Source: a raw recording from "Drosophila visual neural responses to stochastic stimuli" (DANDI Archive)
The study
The authors alter ion channel expression in single cell types of the motion-detection circuit in the optic lobe of living fruit flies, and ask how the timing of excitatory and inhibitory signals sets the speed tuning of motion detection.

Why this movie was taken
It is one of many two-photon recordings made while flies viewed visual stimuli, and was not chosen for what it shows. This female fly carries RNAi against the calcium channel cacophony in CT1, an inhibitory amacrine cell; other flies are controls. The single grey panel shows CT1 terminals in the lobula with GCaMP6f (brighter when calcium rises). The clip covers 59.69 s, from raw frames 1087-1866 of 11577, four averaged per frame (about 0.31 s apart, assuming 13 Hz; the series header says 3 Hz, taken to be an error), so fast changes are blurred. What was shown to the fly during the clip, and when, is not stored. The scale is not recorded. Stored frames appear already motion-corrected, so black margins and jumps can be artefacts; bleaching is uncorrected. Uniform flicker or horizontal stripes are probably stray stimulus light. Contrast is fixed within this movie but set separately for each, so brightness cannot be compared between flies.

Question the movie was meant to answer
How does the calcium signal in CT1 lobula terminals behave over time during a visual stimulus session in a fly with cacophony RNAi in CT1?

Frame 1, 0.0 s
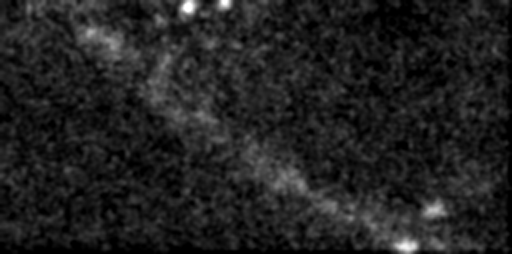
CT1 is a single giant GABAergic amacrine cell per optic lobe, and the diagonal band crossing this frame is probably its sheet of lobula terminals in layer Lo1. In other work, CT1 places one terminal in nearly every visual column, and thin connecting neurites isolate these electrically, so each can act almost as a local unit. Lobula terminals respond to light decrements, driven largely by Tm9 and Tm1, and inhibit the dendrites of T5, the OFF motion detectors. That inhibition, timed against excitation, helps T5 select direction and speed.

Cacophony forms the pore of the fly's Cav2 channel, which admits calcium at presynaptic sites. Knocking it down should shrink or reshape depolarisation-driven calcium entry, and probably GABA release. GCaMP6f reports that calcium, not voltage or release, and this clip alone cannot show how strong the knockdown is.

At this moment the terminals appear to hold low calcium: the band is only modestly brighter than the surrounding neuropil, with patchy, poorly separated swellings along it. A few compact, much brighter spots lie beside or at the ends of the band. They could be active terminals, thicker neurites with more indicator, or autofluorescent material; only changes over time can separate these. One frame cannot distinguish rest from a weak response.

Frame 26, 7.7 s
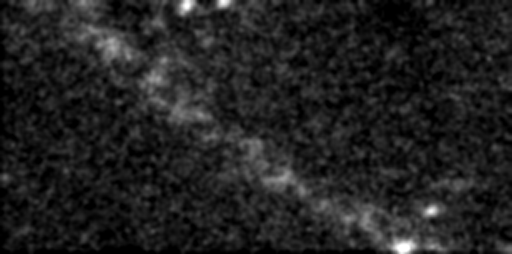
The lobula terminals begin this interval low and then brighten together. The band is faintest at about 1-2.2 s, starts to rise at 2.5 s and is about a third brighter by 4.3-6.8 s, in its lower half at least as much as its upper half. That gain is several times the frame-to-frame noise, and surrounding neuropil does not brighten with it, so stray light is unlikely. A sustained depolarisation of many columns, admitting calcium through residual cacophony or other channels, would fit. CT1 terminals are thought to be nearly isolated electrically, so a joint rise probably reflects shared visual input or internal state. The tissue shifts a little and its correction jumps at 4.6 s, but the rise is already under way, although a change of depth could still contribute.

The spots beside the band divide into two kinds. The brightest spot, at the band's lower end, and a faint process next to it strengthen along with the terminals, so they may belong to CT1 and share its calcium. The isolated spot nearby keeps its brightness, which favours an indicator-rich neurite or autofluorescence, though steadily high calcium remains possible. Without stimulus timing, the rise cannot be called a visual response.

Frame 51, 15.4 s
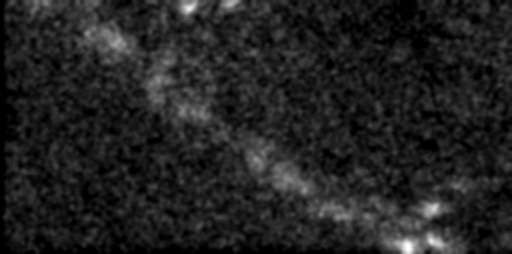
The lobula terminals hold their raised calcium signal to about 10 s and then let it fall. The band is highest at 9.2-9.8 s, weakens from 10.5 s, and reaches a brief low at 13.8 s, nearly 30% down, before recovering by 14.5-15.4 s. The upper and lower halves take part in both the fall and the recovery. A shared depolarisation waning and partly returning across many columns would do this; because the lowest value lasts one sample, with a small sideways shift, movement may have deepened it.

At the lower end, the process next to the brightest spot strengthens abruptly at 14.2 s, about doubling, and is bright by 15.4 s. It does so as the band recovers and with little displacement, so local calcium entry in a CT1 neurite or terminal is a reasonable reading. Such a process moving into the focal plane remains possible, since its bright neighbour changes shape at the same time.

The modest size of these changes fits weakened calcium entry after cacophony knockdown, but equally a weak stimulus or fast responses averaged away.

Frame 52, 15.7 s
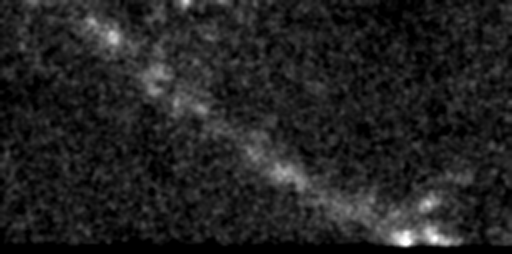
The lobula terminals brighten together by about 15% across this 0.3 s step, just as the tissue, or its correction, moves. The band and the bright spots beside it shift together in nearly the same direction, and the blank margin below them widens. Calcium entry would brighten terminals without displacing them, so displacement and gain need separate explanations. The brain of a living fly often moves with muscle contractions or gut movements, so that is a likely cause of the shift.

The gain appears near the upper end and in the lower half alike, while the isolated spot dims slightly. Selective brightening of the band fits a small calcium rise in many columns. It is a single sample coinciding with the shift, however, so a changed focal plane explains it about as well.

The newly bright process at the lower end persists and strengthens further with the band, as the brightest spot does. Its drawn-out shape here is partly produced by the blank margin cutting across it, so it says little about the process's form.

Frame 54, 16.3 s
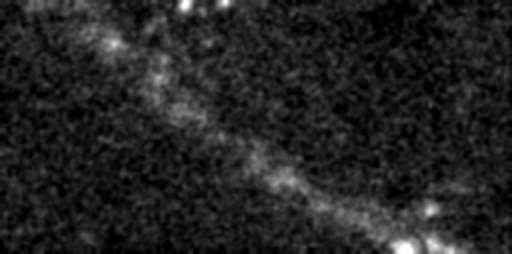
The lobula terminals keep their raised signal while the tissue, or its motion correction, shifts back over about 0.6 s. The whole band and the spot beside its lower end move together, the blank margin disappears, and two compact spots come more fully into view at the opposite edge. After a brief dip at 16.0 s, the terminals are as bright at 16.3 s as at 15.7 s, although they now lie nearly where they did before the shift. A gain that outlasts the displacement is better explained by calcium than by lateral position, though depth need not return along with it.

The compact spots dim and smear at 16.0 s, then are sharp and bright again at 16.3 s. Movement during the averaged frames explains this better than calcium falling and recovering in several separate processes at once, and probably accounts for the terminals' brief dip too. The process at the lower end stays strong once it is fully in view, still varying with the terminals.

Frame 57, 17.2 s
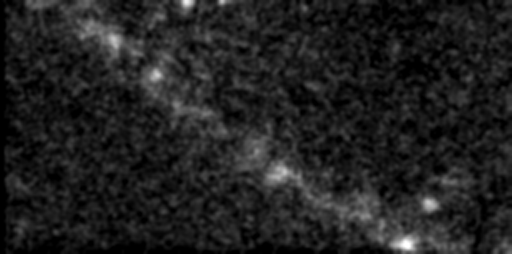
The lobula terminals hold their shared calcium signal until 16.9 s and then begin to lower it at 17.2 s. By 17.2 s two swellings, one near the upper end of the band and one past its middle, look more compact, while parts of the band between and below them look fainter. The tissue, or its correction, shifts again in that sample and the blank margins return, so a slightly different slice through the terminals probably contributes to this rearrangement.

The process beside the brightest spot fades stepwise from 16.3 s and is down to about a third by 17.2 s, having appeared only about 3 s earlier. The brightest spot also weakens, more modestly. Clipping by the image edge cannot explain this, because both are further inside the view when dimmest. Local calcium clearing, which GCaMP6f could follow at this pace, is a good explanation, and most of the fading precedes the last shift. The process drops before the terminals do, so calcium may clear sooner there than along the band. Loss of focus remains possible, but the isolated spot nearby stays bright, which argues against general dimming.

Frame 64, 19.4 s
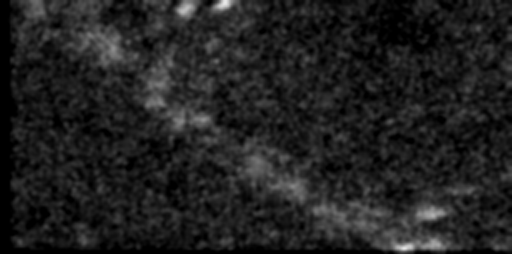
The lobula terminals let their shared calcium signal decline over this interval, with a brief partial return. Both halves of the band fall together by about a fifth from 17.2 to 18.5 s, gain again at 18.8 s, and are low by 19.1-19.4 s. The two swellings that looked compact at 17.2 s soften into the band during this fall. A joint fall across columns with little displacement until 19.1 s fits calcium clearing after a modest depolarisation, though a change in the plane of section is not excluded. At 19.4 s the band and adjacent spots move together and some spots smear sideways, so tissue movement dominates that sample.

The process beside the brightest spot, faint since 17.2 s, reappears by 18.8 s and persists to 19.4 s. It more than doubles in one sample, just as the terminals gain, which suggests brief calcium entry shared with the band. It returns to much the same place relative to its neighbour, so it is a fixed process; refocusing alone could also produce the gain.

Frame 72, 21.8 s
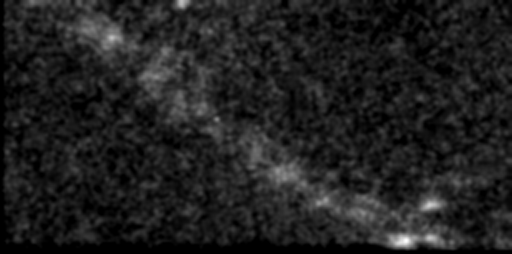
The lobula terminals show two brief shared gains, at 19.7 s and 21.5 s. In each, the band brightens for about one sample, by roughly 15-25% and most in the lower half, then falls back within 0.3 s. The brightest spot and the process beside it strengthen in the same samples, while the isolated spot does not. Short bouts of calcium entry across many columns could do this, blurred here by averaging. Each lasts only one sample, the first with the tissue or its correction well displaced and the second ending as the tissue moves, so movement in depth remains a serious alternative.

One swelling near the upper end becomes compact and brighter by 20.3 s and stays recognisable, though softer, to 21.8 s. Because CT1 terminals are thought to be electrically isolated, calcium rising in a single column is plausible, but a terminal settling into focus is at least as likely.

The process beside the brightest spot persists for the whole interval, weaker around 20.6 s and strong at 21.5 s. Its variation follows the terminals, which favours a process of CT1 sharing their calcium over independent flicker.

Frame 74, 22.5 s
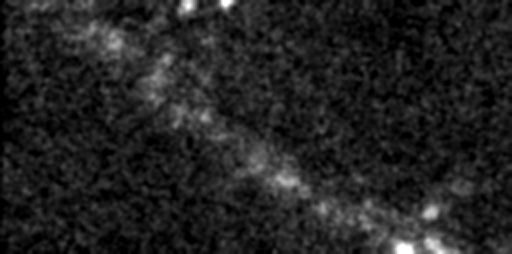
The lobula terminals gain about 10% together over these 0.6 s while the tissue, or its correction, drifts steadily back. The band and the spots beside it move together, the blank margin disappears, and two compact spots return to view at the opposite edge. The gain is largest in the lower half and is reached at 22.2 s, then holds as the tissue continues to move. A modest calcium rise in many columns fits, but the continuous movement means a change of depth could do the same. The isolated spot, smeared sideways at 21.8 and 22.2 s, becomes round by 22.5 s, so motion blur has probably eased, and the swelling just past the middle looks tighter then.

The process beside the brightest spot strengthens with the band and extends obliquely away from it, now without the margin cutting across. Its shape supports a thick neurite or a continuation of the terminal layer. Both spots brighten as they come fully into view, so their gain is weaker evidence for calcium entry than the terminals' own.

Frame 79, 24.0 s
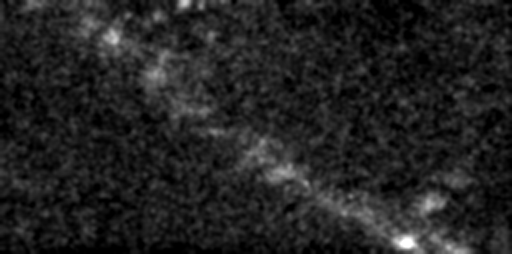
The lobula terminals hold their shared signal to about 23.7 s and then ease slightly by 24.0 s. Within that plateau the texture is rearranged. The swelling just past the middle of the band, compact at 22.5 s, breaks into finer, streaked texture by 23.1-23.4 s and stays softer afterwards, while the swelling near the upper end tightens again by 24.0 s. Calcium falling in one column and rising in another could do this, since CT1 terminals are thought to act almost independently. However, the streaks suggest movement during the averaged frames, and by 23.7-24.0 s the tissue has shifted slightly toward the upper edge, carrying one compact spot mostly out of view.

The process beside the brightest spot drops at 22.8 s, when the tissue has not yet moved, and is down to less than half by 24.0 s. It weakens before the terminals do, so calcium may clear sooner in it, though focus could also favour one over the other. The isolated spot flickers, then becomes broad and diffuse by 24.0 s, which more likely reflects movement or focus than a calcium decline.

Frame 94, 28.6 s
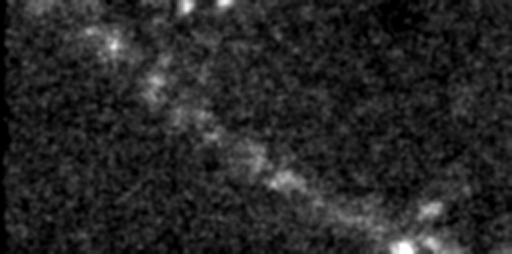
The lobula terminals lower their calcium signal together and then raise it again, the clearest shared change so far. At 26.2-26.5 s, swellings in the upper half of the band briefly separate into distinct beads, probably single columnar terminals or small groups. The band then falls by about 30% between 26.2 and 26.8 s, stays low at 27.1 s, and climbs steadily to or slightly above its former level by 28.3-28.6 s. The fall is strongest in the middle and lower terminals, and the swelling nearest the upper end changes least. It happens with the tissue almost still, and the isolated spot does not dim, which argues against displacement or general dimming. A brief loss of depolarising drive to many columns, followed by renewed calcium entry, fits best; a movement purely in depth is not excluded.

At the lower end, the brightest spot and the process beside it follow the same course. The process nearly disappears from 26.5 to 27.7 s and about quadruples by 28.6 s, when the tissue or its correction has shifted a little. Both probably share the terminals' calcium and belong to CT1. Without stimulus times this cannot be tied to a visual event.

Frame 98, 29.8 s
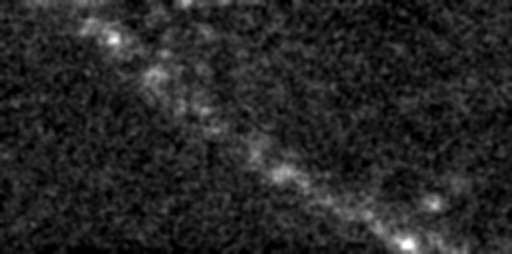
The lobula terminals reach the top of their shared calcium rise near 28.9 s and have begun to decline by 29.8 s. Upper and lower halves are both high at 28.9-29.2 s and about a tenth to a sixth lower by 29.8 s. The swelling nearest the upper end stays bright and is slightly more compact at 29.8 s, while its neighbour is briefly point-like at 28.9 s, then broad and almost hollow by 29.5-29.8 s. That change of shape fits a slightly different slice through a cluster of terminals better than one terminal clearing calcium, though noise contributes.

The process beside the brightest spot is strongest at 28.9 s, weakens stepwise and is less than half as bright by 29.8 s, with its neighbour dimming more modestly. From about 29.2 s the tissue, or its correction, moves toward the upper edge, bringing both further into view, so edge clipping cannot explain their fading. They dim with the terminals, and the process begins before the main movement, which fits calcium clearing throughout this part of CT1. The isolated spot weakens only in the last sample, where a focus change accompanying the movement is likely.

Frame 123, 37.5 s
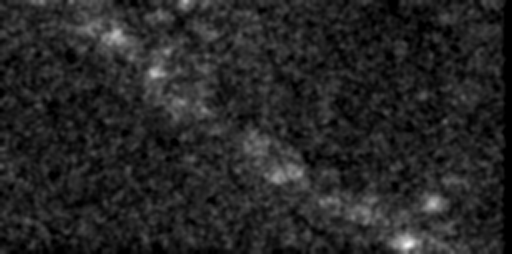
The lobula terminals go through a slow fall, an abrupt shared rise and another decline. The band sinks from 29.8 s to a low at 33.2-33.5 s, jumps by 34.2 s, and at 35.1-35.4 s is about half as bright again as at 33.5 s, before fading to a low level by 37.5 s. Both halves take part, the lower one slightly more. The tissue hardly moves over the rise, the isolated spot does not brighten, and the neuropil changes little. A depolarisation reaching many columns, admitting calcium through residual cacophony or other channels, fits well, although movement in depth alone cannot be excluded.

The brightest spot and the process beside it follow the same course: the process is almost absent at 33.5 s, peaks at 35.1 s and is faint again by 37.5 s. This suggests that it carries the terminals' calcium signal and is part of CT1.

The swelling nearest the upper end, compact until 31.1 s, is softer by 37.5 s while its neighbour tightens, a rearrangement on top of the shared change. A faint streak recurs beside the isolated spot, most clearly at 31.1 s. It suggests that this spot is the thick part of a neurite, which would weaken the autofluorescence reading, though the streak is close to the noise.

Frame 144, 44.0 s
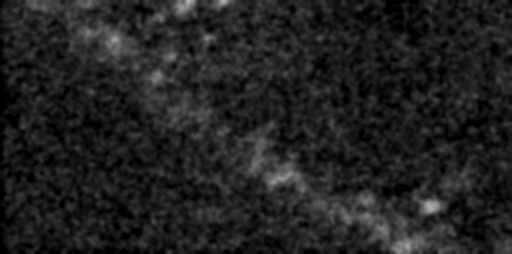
The lobula terminals show a sharp shared calcium rise. From a low level at 38-40 s, the whole band brightens by about 30% in a single sample, at 40.6 s. The lower half becomes a nearly continuous strip, stays high to about 42 s and is close to its earlier level by 43.1 s; terminals nearer the upper end gain slightly less and fade sooner. The tissue barely moves at the onset, and neither the isolated spot nor the neuropil brightens in parallel, which argues against stray light or displacement. A fast rise with a decay over some 2 s is the time course expected of calcium entering many columns together and being reported by GCaMP6f, through residual cacophony or other channels.

The process beside the brightest spot strengthens briefly at 39.7 s, about triples at 40.6 s in step with the band, and is dim by 41.8 s while the lower terminals stay bright. It may clear calcium faster than they do, or be crossing the focal plane.

Most of the rise has gone before the final drop at 44.0 s. That last step coincides with a shift that brings compact spots back at the upper edge, so it cannot be read as calcium clearance alone.

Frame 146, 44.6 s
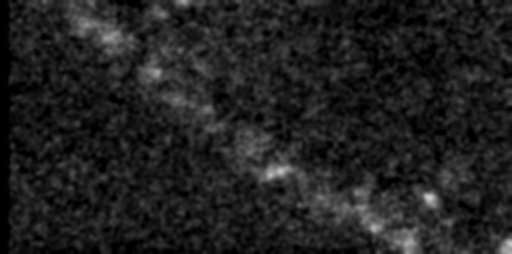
The lobula terminals recover part of the signal lost at 44.0 s, but do not rebuild the shared rise seen around 41 s. Both halves gain about a sixth by 44.3 s and ease slightly by 44.6 s, still patchy. The tissue has moved only a little sideways at 44.3 s and returns toward the upper edge at 44.6 s, so part of the dip at 44.0 s was probably movement, and the weaker level now is probably nearer the terminals' true calcium. The process beside the brightest spot stays faint, so no calcium rise is shared with it here.

The clearest local change is in the swelling just past the middle, which becomes more compact and brighter by 44.3 s and stays compact at 44.6 s, while the faint streak above it rounds into a diffuse patch. Calcium entering one or two nearly isolated columns could brighten that swelling. However, the isolated spot also tightens by 44.6 s, and neighbouring terminals are redrawn during the same movement, so sharper focus is more likely.

Compact spots leave view at the upper edge as a bright structure enters beyond the isolated spot, which is displacement rather than activity.

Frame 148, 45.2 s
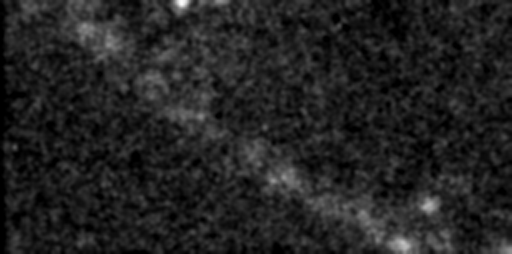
The lobula terminals show no shared calcium rise; at 45.2 s the band dims by about a tenth as the tissue, or its correction, shifts toward the lower edge. The swelling just past the middle, compact at 44.6 s, rounds up by 44.9 s during a small sideways shift, then spreads into a dim, grainy patch by 45.2 s. In other work, GCaMP6f signals can decay over a few hundred milliseconds, so calcium clearing from one or two nearly isolated columns is possible. However, terminals in both halves dim in the sample with the largest displacement, and a swelling in the upper half opens into a faint ring, which suggests a different slice through terminals.

The brightest spot and the process beside it gain slightly while the band dims, the reverse of their usual joint changes, which also points to movement rather than calcium. The isolated spot is round again at 45.2 s and does not follow the fading terminals. The spot returning at the upper edge reflects displacement. The brief brightening near 44.3-44.6 s is therefore not a sustained response.

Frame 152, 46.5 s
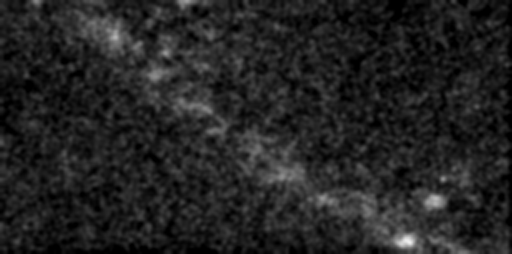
The lobula terminals show a brief, weak gain, shared by both halves of the band. From the low at 45.2 s they brighten to a small maximum at about 46.2 s, a fifth higher. Around 45.8 s the swelling past the middle broadens and the terminals below it merge into a more continuous strip, but by 46.5 s they are patchy again. Calcium entering several columns and clearing could do this, as at 40-42 s. This gain is smaller and shorter, however, and starts from a sample depressed by movement. The process and the brightest spot peak at 45.8 s and soften at 46.2 s, slightly ahead of the band, so a weak calcium rise and a passing focus change are both plausible.

By 46.5 s the tissue, or its correction, has moved slightly toward the upper edge. Terminals in the upper half resolve into small beads and a thin curved line, perhaps connecting neurites in a different slice, though noise is close.

The isolated spot elongates at 45.5 s, with the faint streak returning beside it. That modestly supports its being part of a neurite, but not that it is active.

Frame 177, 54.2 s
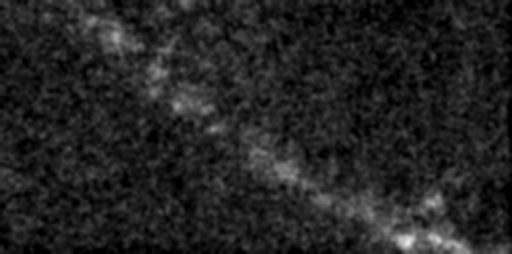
The lobula terminals show another shared calcium rise late in this interval, resembling the one at 40-42 s. From 46.5 to 51.1 s they stay low and patchy, dipping further at 51.4 s. At 52.3 s the band brightens in both halves, about 25% above its preceding low level by 52.6-52.9 s, and stays raised to 53.8 s before weakening in the last sample. The tissue is almost still at the onset, the neuropil does not change and the isolated spot does not brighten, which argues against displacement and stray light. A modest depolarisation of many columns, admitting calcium through residual cacophony or other channels, fits well.

The process beside the brightest spot, nearly absent at 51.7 s, triples in one sample at 52.3 s, and the brightest spot strengthens with it. It also rose with the band at 28.6, 35.1 and 40.6 s, so they probably share a calcium signal, and the process is likely to be part of CT1. The process weakens at 53.2 s and is strong again at 53.5-53.8 s, perhaps a second bout of calcium entry that the terminals barely show. One focal plane favouring both remains an alternative.

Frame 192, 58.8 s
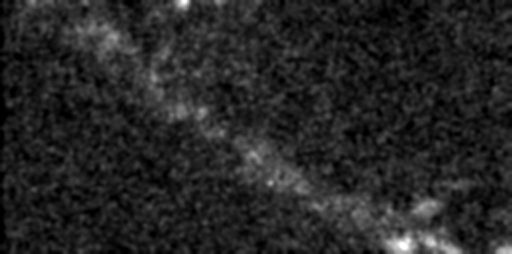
The lobula terminals regain their shared calcium signal at 54.8 s and lose it within about 1.5 s. The band is brightest and most continuous at 54.8-55.1 s, in both halves, then steps down and is back near its low level by 56.3-57.2 s, while the tissue keeps nearly the same position. Calcium clearing after a modest rise across many columns fits that decline. A further dip at 57.8 s coincides with a shift of the tissue or its correction, which brings other bright spots in at the edges, so that part may be movement. By 58.8 s the terminals are partly recovering.

The process beside the brightest spot is vivid at 54.8 s and fades in step, reaching a quarter of that by 57.2 s, when the band is also low. It strengthens again at 58.8 s as the terminals climb from their dip. This supports a calcium signal shared by the process and the band, larger in the process.

At 56.6 s a faint streak runs obliquely from the isolated spot, supporting a neurite there. Without stimulus times or a control, these gains cannot be assigned to visual responses or to the knockdown.

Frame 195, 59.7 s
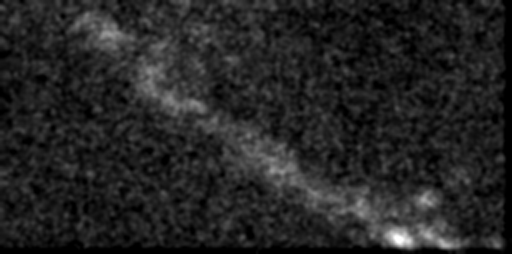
The lobula terminals end the clip with their shared signal partly restored. The band continues its recovery to 59.1 s with the tissue still, dips at 59.4 s, then in one sample becomes a smoother, more continuous strip, just as the tissue or its correction shifts toward the upper edge and the compact spot there leaves view. The last step may therefore reflect position as much as calcium entry. The gain to 59.1 s is better evidence for calcium, because the process beside the brightest spot strengthens sharply in the same sample without displacement. The gains around 41 and 55 s had also largely faded before any large displacement, so position alone does not explain them.

The isolated spot stays elongated to 59.4 s, then rounds and dims slightly, without following the band's gains.

Across the clip, CT1 terminals show low, patchy calcium with repeated modest rises shared along the band. They may be visual responses, weakened by the knockdown or by ineffective stimulation, or changes of internal state; fast responses averaged away also remain possible.

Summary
CT1 is a giant inhibitory amacrine cell whose lobula terminals, one in nearly every visual column, respond to light decrements in other work and inhibit T5 dendrites (PMC6338461, PMC8371135). Cacophony carries presynaptic calcium entry, so its knockdown should weaken or reshape the calcium that GCaMP6f reports.

Here the terminals kept a modest, patchy signal that rose and fell together along the band throughout the minute, mostly within about 20% of its typical level. They were low at 1-2 s, raised at about 4-10 s, and raised again near 16, 23, 29, 35, 41 and 52-55 s, with lows near 14, 27, 33.5, 51.4 and 57.8 s. The upper and lower halves agreed closely. The brightest spot and the process beside it followed the same course, while the isolated spot and the surrounding neuropil did not. The rise at 40.6 s took one sample with the tissue almost still and decayed over some 2 s. Sideways movement explains little of this; a few samples (15.7, 44.0, 45.2 and 59.7 s) are affected by shifts, and movement in depth cannot be excluded.

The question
The movie answers this partly. CT1 lobula terminals in this fly showed repeated, small, shared calcium fluctuations, with no clear net trend along the band. The frames at 1.5, 27.1, 33.5 and 51.4 s show low states; those at 16.3, 28.9, 35.1, 40.6 and 54.8 s show raised ones. From 16 to 41 s the rises came about every 6 s, which could reflect repeated stimuli, but stimulus times are missing and the regularity is only modestly stronger than chance. The clip alone cannot show an effect of cacophony knockdown. In one control fly's clip the terminals also changed together, with deeper dips, and in another knockdown fly less; different, unknown stimuli and movement prevent a conclusion from that.

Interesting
1. Columns rose and fell together although CT1 terminals are thought to be nearly isolated electrically. A wide stimulus or a change of internal state driving all columns is more likely than spread within CT1. Confidence is good that the signal is shared, moderate that it is calcium. A calcium-insensitive red marker recorded alongside GCaMP6f, with stimulus timing, would test it.

2. The process beside the brightest spot changed with the band but by more, nearly vanishing at 27.1 and 33.5 s and strong at 28.9, 35.1 and 40.6 s. It often faded before the lower terminals (16.3-17.2, 40.6-41.8 s). It is probably part of CT1 with faster or larger calcium changes. Confidence is moderate, because focus may add to it. A volume stack with a membrane marker would trace it, together with the faint streak beside the isolated spot (31.1, 56.6 s).

3. The tissue shifted repeatedly (15.7, 29.8, 44.0 s) and drifted slowly toward the upper edge over the clip. Muscle or gut movement is likely, and behaviour could also change CT1 activity. Confidence is low, since motion correction may contribute. Filming the fly and examining the raw frames would test it.

